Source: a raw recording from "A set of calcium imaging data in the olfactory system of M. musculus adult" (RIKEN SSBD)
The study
In vivo two-photon GCaMP imaging of the adult mouse olfactory system (sensory neuron cell bodies, their axon terminals in glomeruli, and mitral/tufted cells), comparing activity during nasal airflow and during odors at several dilutions.

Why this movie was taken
It is one of many trials, here with increased nasal airflow (rates unknown); the same series includes amyl acetate trials. The field is olfactory bulb glomeruli; the label is inferred to be in mitral/tufted cell dendrites. GCaMP (variant not recorded) brightens when calcium rises. Artificial sniffing, one cycle per 0.6 s, is inferred. Stimulus times are not recorded; onset near 43 s is inferred from sampled trials of the series, and the end is unknown. Both panels show the same 505 x 24 µm strip. Top: gray fluorescence, lightly smoothed. Bottom: dF/F against the 36-41 s mean, 4 µm blur; black no change, red +30%, yellow +80%, white +150% or more, blue -25%, cyan -50%. There are 253 frames 0.111 s apart, each the mean of 3 scans, covering 36.0-63.9 s of a 70 s recording. Detector offset was not subtracted, and motion and bleaching were not corrected, so drift can mimic signal. The trial was not chosen for its content and may be uneventful.

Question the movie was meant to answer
Does fluorescence in this strip change when nasal airflow is increased, and if so where, when and in which direction?

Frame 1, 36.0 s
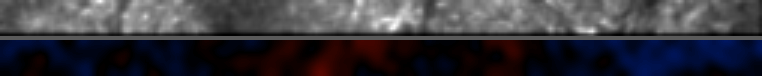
Glomeruli of the olfactory bulb, balls of neuropil where the axons of sensory neurons sharing one odorant receptor synapse onto mitral and tufted cell dendrites, fill this strip. The GCaMP is probably in those dendrites, so its brightness would report calcium entering through voltage-gated channels and glutamate receptors as the output neurons are driven. Periglomerular and short-axon cells, unlabelled here, inhibit both the axon terminals and the dendrites, so a glomerulus can be excited or suppressed. From other work, many sensory neurons respond to air pressure as well as odor, through the same cAMP cascade, so each sniff can deliver a rhythmic input even in clean air. The experiment asks how raising nasal airflow shifts this activity, and whether glomeruli differ.

For now the circuit is in its reference period, well before the inferred onset. Resting fluorescence shows mottled, dendrite-like neuropil in several bright patches, separated by dimmer gaps that may be glomerular borders or vessels. Calcium sits modestly above its local mean in the middle patches and slightly below it toward one end, in a broad, weak pattern. That could be ongoing sniff-driven or spontaneous activity differing among glomeruli, but a slight tissue shift would look similar, and one frame cannot separate them.

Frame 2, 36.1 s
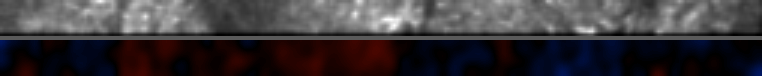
The glomeruli stay near their resting calcium, with no clear response over this single tenth of a second. The middle patch remains about 4-5% above its mean in both frames, the most consistent feature so far. The low signal near one end has returned almost to baseline, a patch toward the opposite end has edged from just below its mean to about 3% above, and a small raised spot beyond the middle has shrunk.

Rises this quick are possible if a sniff-timed volley of receptor-axon input depolarizes the dendrites, since the interval is about a sixth of the inferred 0.6 s cycle. Falls can be nearly as quick if the indicator is a fast one: GCaMP6f, for example, is reported to decay with about 150 ms (PMC7378796). The variant is not recorded here, so speed alone cannot rule calcium in or out. Slight tissue movement could mimic changes of this size, and the low-signal end should not be read as sustained inhibition. Repetition at the sniff period would favor rhythmic synaptic drive.

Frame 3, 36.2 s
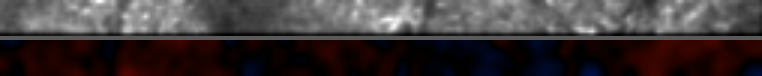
The glomeruli are still at rest, and their small departures from baseline are changing place, with no build-up into a response. The middle patch eases from about 5% to 2% above its mean, while neuropil toward both ends rises to about 3-4% above, including one region that was just below it a frame ago. The resting dendritic texture looks unchanged.

A sniff-timed volley of axon input could raise dendritic calcium this fast in some glomeruli, at different phases of the cycle, while others are already clearing theirs. The middle patch's fall of a few percent in a tenth of a second is small enough for calcium extrusion and GCaMP unbinding to produce. Because each change covers a whole patch, photon noise is the weaker explanation, although slight tissue movement could still contribute. Changes of this size set the level that any airflow response must clearly exceed.

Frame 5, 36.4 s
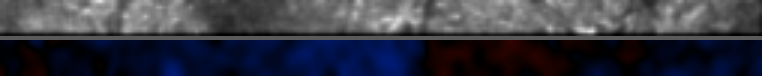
Calcium in the middle glomerular patch is probably running down between bouts of input. Its neuropil goes from about 2% above its mean to about 8% below it in two successive steps, while its bright dendrite-like strands dim in place. With the small excess seen at 36.0 and 36.1 s, this makes a steady fall over about 0.3 s. Calcium extrusion and GCaMP unbinding could produce it after a sniff-timed volley. Because the reference averages several cycles, such a trough need not mean active inhibition.

The drop stops sharply at a narrow dark gap, perhaps a glomerular border or vessel, and the neuropil beyond stays slightly above its mean, which suggests separately driven glomeruli. Yet the decline also covers the dim region on the patch's other side, and weaker drops appear toward both ends, so a small focus shift could contribute. A rebound near 36.6-36.7 s would favor sniff-locked drive.

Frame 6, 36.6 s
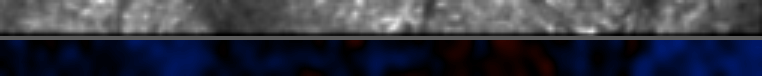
Dendritic calcium in the middle glomerular patch recovers from its trough of about 8% to about 2% below its mean, while the patch on the near side of the dim zone and the neuropil toward the far end, past the patch beyond the gap, both sink to about 6-7% below theirs. The middle patch's small excess was largest at 36.1 s, so one inferred cycle is not complete until about 36.7 s. It is still climbing now, on course for the rebound I proposed, but this is not yet a full cycle and remains weak support for sniff-locked drive.

The far end was slightly high at 36.2 s and slightly low at 36.4 s, so its fall may be another decay between volleys, later than the middle patch's, and the near-side patch follows the same later course. From other work, glomeruli can follow the sniff at different phases. The patch just beyond the gap stays weakly raised but is more broken up. Since the resting texture holds its place, sideways movement is unlikely, but a small tilt in focus could still lift one region and dim another.

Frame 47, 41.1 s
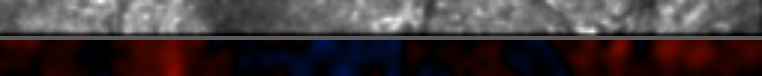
The glomeruli are still in their reference state, with calcium cycling about a steady mean. The far end, clearly low at 36.6 s, now sits about 6% above its mean, and so does the patch on the near side of the dim zone, at about 8%, where one narrow spot reaches 16%. Both were high at 40.5 s, fell below the mean by 40.8 s and have risen again, so their earlier lows were phases of a fluctuation, not lasting inhibition.

The middle patch runs out of step, low at 40.5 s, raised at 40.9 s and low again now. Every patch repeats at about 0.60 s over this interval, with swings of only 2-6% either side of the mean, and the middle patch leads the near-side patch by about 0.13 s and the far end by about 0.17 s. That fixed period and order favor sniff-timed axon input reaching glomeruli at different phases. The dim zone keeps exact time with the middle patch, so it may carry its out-of-focus light, and a sniff-driven focus shift could contribute to either. An airflow response must stand above this rhythm.

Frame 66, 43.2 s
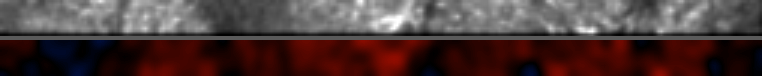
Near the inferred airflow onset, most glomeruli along the strip sit slightly above their reference calcium together, but this is not yet a clear response. The middle patch fell below its mean at 43.0-43.1 s, then rose to about 11% above it within about 0.1 s, most strongly along its bright dendrite-like strands beside the gap, which reach nearly 20%. Its largest resting crest, at 39.7 s, was about 13%, so this rise is still within its rhythm. The near-side patch dipped at 43.1 s and rebounded to about 8%, also a resting size.

The nearer part of the far-end neuropil behaves differently: its crests have crept up from about 5% at 41.1 s to 13% at 43.0 s, before any sharp rise. Spontaneous drive or slow tissue drift could do this, so the baseline there was not fully steady. Stronger airflow could now be recruiting mechanically sensitive axons, but the near end remains partly low and the dim zone rises too, so nothing yet separates a new volley from the ordinary one. Larger peaks or a raised trough over the next cycles would indicate an airflow effect.

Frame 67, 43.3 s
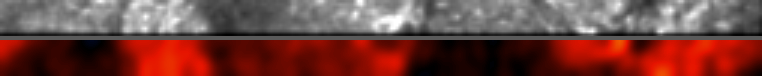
The glomeruli now show their first rise that stands above the resting rhythm, probably because a stronger volley of receptor-axon input is depolarizing mitral and tufted dendrites. In about 0.1 s the near-side patch climbs from about 8% to 28% above its mean, the neuropil toward the far end from 5-9% to 21-24%, and the near end's tip from 3% to 15%, with small spots higher still and the dendritic texture brightening in place. The middle patch rises less, to about 17%, just above its largest resting crest, and stays brightest beside the gap. The patch just beyond the gap stays within 3-5% of its mean.

That selectivity, with a sharp edge at the gap, argues against a uniform focus shift, though not against a local tilt. The rise falls in the part of the 0.6 s cycle when the near-side patch and far end normally climb, so this looks like the usual volley made several times larger, not one arriving at a new phase. In other work on rats, airflow through the nose without added odor was enough to impose a respiratory rhythm on mitral and tufted cells (PMC3027679). Glomeruli probably differ in their axons' pressure sensitivity or local inhibition. Persistence over further cycles is the test.

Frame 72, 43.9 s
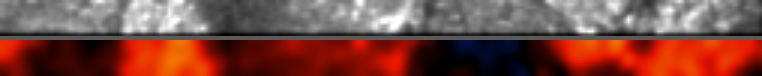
The airflow-like response persists for a full cycle, so mitral and tufted dendrites in a subset of glomeruli are probably receiving stronger receptor-axon input. The near-side patch, the far-end neuropil and the near tip crest at about 43.5 s, averaging roughly 40% above their means. What I called the far end behaves as two zones: its inner one, split off by a dim notch, crests last at 43.5-43.6 s with spots near 80%, while spots in the outer reach about 60%. All then sag only partway, to about 25-30%, and the near-side patch and outer zone are already climbing again at 43.9 s, about 0.6 s after the first rise. This raised trough, my earlier test, suggests calcium from a new volley adds to what has not yet cleared.

The middle patch falls to about 3% by 43.6 s and rebounds to 19% at 43.9 s. Its trough normally lies 4-8% below its mean and its crest 5% above, so it too is lifted, by roughly 10%, but far less than its neighbours; a cyclic focus shift could add to this. The patch beyond the gap stays slightly above its mean until 43.8 s and then returns to it, with no excitation beyond its resting swing.

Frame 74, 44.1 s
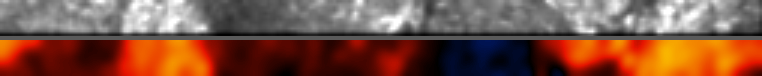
A second volley is probably reaching the airflow-responsive glomeruli, adding calcium to what mitral and tufted dendrites had not yet cleared. The near-side patch jumps from about 41% to 49% above its mean in the first 0.1 s and then levels off, while the outer far-end zone keeps rising, from 33% to 52% on average with spots near 70%, about 0.6 s after its 43.5 s crest. The near tip climbs to about 33%. The inner far-end zone barely recovers, from 28% to 32%, well short of its first crest of 44%. The response is therefore already weakening there while it still builds in the outer zone, so the earlier ranking, with the inner zone strongest, was not a fixed difference in sensitivity.

The middle patch falls from 19% to 11%, again ahead of its neighbours and still somewhat lifted over its resting cycle. The patch beyond the gap slips to about 2% below its mean, no deeper than its resting troughs. Periglomerular or short-axon cells driven by active glomeruli may be suppressing its dendrites or axon input, but an ordinary trough would look the same, so only a dip that lasts through the next cycles would favor real suppression.

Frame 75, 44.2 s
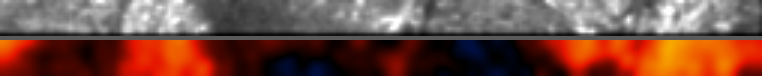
The responsive glomeruli are passing the crest of the second volley, and calcium is probably starting to clear from their mitral and tufted dendrites faster than new input adds to it. The near-side patch slips from about 48% to 36% above its mean, while the outer far-end zone eases only from 52% to 47% and stays the strongest, as expected if its cycle runs slightly later. The inner far-end zone and the near tip remain about 30% up, so the lifted floor persists in these glomeruli.

The middle patch continues down to about 5% above its mean, leaving its clearest excess in the strands beside the gap, and small areas toward the dim zone dip just below theirs. This fits its own, earlier cycle, though the shared fall with the dim zone keeps out-of-focus signal or a focus shift possible. The patch beyond the gap returns to its mean, its dip breaking up. So far its changes are no larger than its resting fluctuation, which peaks later than the other patches', and they do not yet show suppression by its active neighbours.

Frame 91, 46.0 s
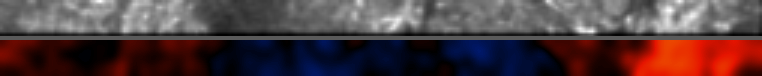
The airflow response is fading in most of the responding glomeruli but persists in one, so receptor-axon input to mitral and tufted dendrites is probably adapting at different rates. The near-side patch's crests shrink cycle by cycle, to about 30% at 44.6 s, 19% at 45.2 s and 11% at 45.9 s, and its trough touches its mean at 45.5 s; the near tip and inner far-end zone also lose most of their rise, so their lifted floor is almost gone. Averaged over the cycle, the inner zone and near-side patch halve within about a second of their peaks. The outer far-end zone still swings between 20% and 34% in the last cycle, which argues against a simple end of stimulation, although slow clearance could prolong it. In other work, prolonged cAMP reduces the sensory channels' response through calmodulin feedback (PMC7198493), and glutamate input onto mitral and tufted dendrites often adapts over successive sniffs (PMC8059884).

The patch beyond the gap has stayed 2-6% below its mean, crests included, for several cycles since about 44.5 s. That is small but outlasts its resting troughs, so sustained suppression is now plausible. The field also slides sideways by less than a micron in this interval, so drift could contribute. The middle patch has lost its lift and cycles between about 5% above and 8% below its mean, lower than before onset, with the dim zone sharing its lows.

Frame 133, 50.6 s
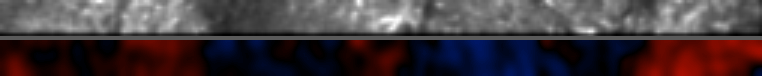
The last strongly responding glomerulus has lost most of its elevated calcium, so mitral and tufted dendrites across the strip are receiving mostly rhythmic, sniff-timed input. The outer far-end zone, up 20-34% at 46 s, now averages about 10% up, cresting near 15% and falling to about 4% at 50.4 s. Its resting troughs were 5-8% below its mean, so its floor is still lifted, though far less than before. Slow adaptation of its receptor axons could explain this gradual decline, as could slow clearance after an end of stronger airflow; the unknown stimulus end prevents a choice.

The near-side patch also cycles weakly, slightly below its mean at 50.3-50.4 s and above it by 50.5 s. The middle patch bottoms at 50.3 s and peaks at 50.5 s, ahead of the far end by the same 0.1-0.2 s as at rest, so the sniff rhythm has kept its period and order throughout the response.

The patch beyond the gap stays 2-5% below its mean, and the middle patch and dim zone now average about 3% below theirs. If these are real, some glomeruli lose tonic drive or are inhibited while another stays excited. Local focus drift remains possible; uniform bleaching fits poorly, since other glomeruli still exceed their means.

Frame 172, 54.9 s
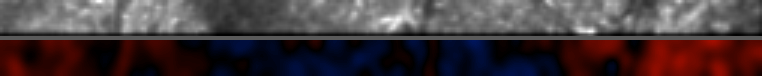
The glomeruli are close to their resting rhythm, and most of the calcium that mitral and tufted dendrites accumulated early in the airflow response has probably been cleared, though not quite all. The outer far-end zone now dips about 3% below its mean at 54.6 s before rebounding to about 13% at 54.8-54.9 s. Averaged over the cycle it is still about 7% up, and the near-side patch about 3%, so a weak extra drive seems to remain. The outer zone's floor has fallen further since 50.6 s, while its crests have changed little. Largely adapted axons still facing stronger airflow would look like this, and so would slow recovery after it ended.

The middle patch again leads slightly, lowest at 54.5 s and highest at 54.7 s. That repeated lag fits different input phases, although the dim zone still shares the middle patch's swing.

The patch beyond the gap reaches its mean at 54.5-54.6 s, then dips about 3% as its neighbours rise, which is its usual late phase. Averaged over the cycle its deficit has shrunk to about 1%, so whatever held it down is weakening gradually; steady bleaching would have deepened it.

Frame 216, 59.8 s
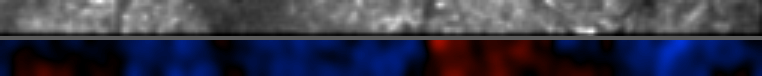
The airflow-responsive glomeruli drop together into a deficit, probably because the extra drive stops and leaves adapted axons or lingering inhibition behind. The change is abrupt. The near-side patch misses its crest at about 55.4 s and is 10% below its mean by 55.7 s; the outer far-end zone goes from about 5% above its mean at 55.5 s to 7% below at 55.8 s; the inner zone and near tip sink a few percent. From 55.6 s the patch beyond the gap does the reverse, rising from slightly below its mean to about 8% above it by 57 s. The near-perfect settling seen at 54.9 s was therefore the end of the response, and a second event followed.

The states then last: in the final cycle here the outer far-end zone stays 5-13% below its mean, about 20% in one part, the near-side patch 3-11% below, and the patch beyond the gap 2-10% above. The middle patch still cycles, peaking at 59.5 s, so rhythmic input continues.

An end to stronger airflow could unmask adaptation in the responders while releasing the other patch from suppression. In other work, calcium suppression in mitral and tufted dendrites nearly always came with reduced glutamate input (PMC8059884), so lost excitation is as good a candidate as lateral inhibition. Bright spots inside the rising patch contribute most of its local peaks. The texture slides sideways by only a few tenths of a micron at the step, but a small tilt in focus remains possible; uniform bleaching is not.

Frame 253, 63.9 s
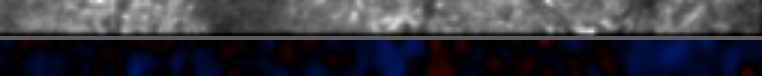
The glomeruli end near their reference calcium but still cycling, so rhythmic receptor-axon input to mitral and tufted dendrites probably continues without the extra airflow drive. The middle patch has recovered past its reference in this interval, with crests of about 10-13% and a cycle average of about 4% between 61 and 63 s, the opposite of its slight deficit during the response. In the last cycle it rises from about 4% below its mean at 63.5 s to 6% above at 63.7 s, with spots near 12%, then falls back. The near-side patch and outer far-end zone are low at 63.5-63.6 s and recover by 63.8-63.9 s, so the middle patch still leads, although the dim zone again shares its swing.

The outer far-end zone stays below its mean all cycle, by about 13% at its trough and 4% at the end. The near-side deficit has largely recovered, to about 2-3% on average, so the loss of drive is lasting only in the outer zone. The patch beyond the gap falls from about 5% at 63.5 s to its mean as the far end recovers. It has peaked at this late phase of every cycle since the start, so a fixed sniff-phase difference explains the opposition more simply than reciprocal inhibition, and its slower excess has also faded. A focus tilt could contribute to these slow offsets.

Overall, the clearest airflow-like effect was a selective, transient calcium rise from about 43.3 s; the late deficits are smaller.

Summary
Each glomerulus pools axons of sensory neurons sharing one odorant receptor onto mitral and tufted dendrites, where the GCaMP probably sits. Before 43 s, calcium cycled by 2-6% around its mean, every 0.60 s in all the neuropil, supporting sniff-locked input. The middle patch peaked first, the near-side patch and outer far-end zone 0.13-0.17 s later, the near tip and inner zone about 0.25 s later, and the patch beyond the gap nearly 0.4 s later. This clock and order persisted to the end.

From about 43.3 s, the near-side patch, near tip and both far-end zones brightened by 35-50% on average, with spots near 80%, probably because each volley became several times larger and added calcium faster than it cleared. Crests in the outer far-end zone followed near 43.5, 44.1 and 44.7 s. The middle patch was lifted by only about 10%, for about three cycles.

The cycle average then halved within about a second in the inner zone and near-side patch, and in about two seconds in the outer zone, which stayed weakly raised until about 55.5 s. Meanwhile the middle patch and the patch beyond the gap sat about 3% below reference. Within about half a second around 55.5 s, the outer zone and near-side patch stepped to roughly 10% below reference, while the patch beyond the gap began rising to about 8% above. The near-side patch and middle patch recovered by 61-63 s; the outer zone did not.

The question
The movie answers partly. Fluorescence rises from about 43.3 s in the near-side patch, near tip and both far-end zones, five to ten times the resting swing (compare 36.6 with 43.9 s). By 46.0 s, only the outer far-end zone remains strong. The middle patch rises briefly and weakly. Fluorescence falls, by 3-6%, in the patch beyond the gap and middle patch during the response, and by about 10% in the responders after 55.5 s.

An amyl acetate trial of the same field helps with the artefacts. There too, strong rises begin near 43 s and end about 12 s later, the near-side patch then undershoots, and the patch beyond the gap dips and then jumps up, in partly matching spots. A chance focus drift would not repeat at those times, so the step at 55.5 s probably marks the stimulus end. Stimulus-locked tissue movement is not excluded; the sideways drift in this trial was under 1 µm. In that trial the middle patch roughly doubles its brightness, so its weak response here reflects selectivity, not a silent glomerulus. The rises are clear, but airflow as their cause is taken from the trial label: neither recorded airflow timing nor a constant-flow control is available.

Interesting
1. Responders undershoot and the patch beyond the gap rebounds when the drive apparently ends. Adapted axons, lost glutamate input or released inhibition could each do this; in other work, suppressed calcium in these dendrites nearly always came with reduced glutamate input (PMC8059884). Confidence is high for the step, moderate for its being stimulus offset, low for mechanism. Test by varying airflow duration with recorded valve times, a glutamate sensor and a calcium-insensitive reference dye.

2. Glomeruli lose their extra calcium at different rates while the sniff rhythm keeps its period. If airflow lasted until 55.5 s, this is adaptation during stimulation. Receptor axons may adapt differently through calmodulin feedback (PMC7198493), or presynaptic inhibition may differ. Confidence is high for the difference, low for mechanism. Test by imaging axon terminals and dendrites together, with and without GABA-B blockade.

3. The middle patch has the largest resting rhythm yet one of the weakest responses to increased airflow, and the lags between patches barely change. Resting sniff drive and sensitivity to added airflow may therefore be set separately in each glomerulus. Confidence is moderate for the fixed lags, which recur in the amyl acetate trial before stimulation, and low for the interpretation, since the dim zone shares the middle patch's swings. Test with motion-corrected imaging over graded flow rates at several sniff frequencies.

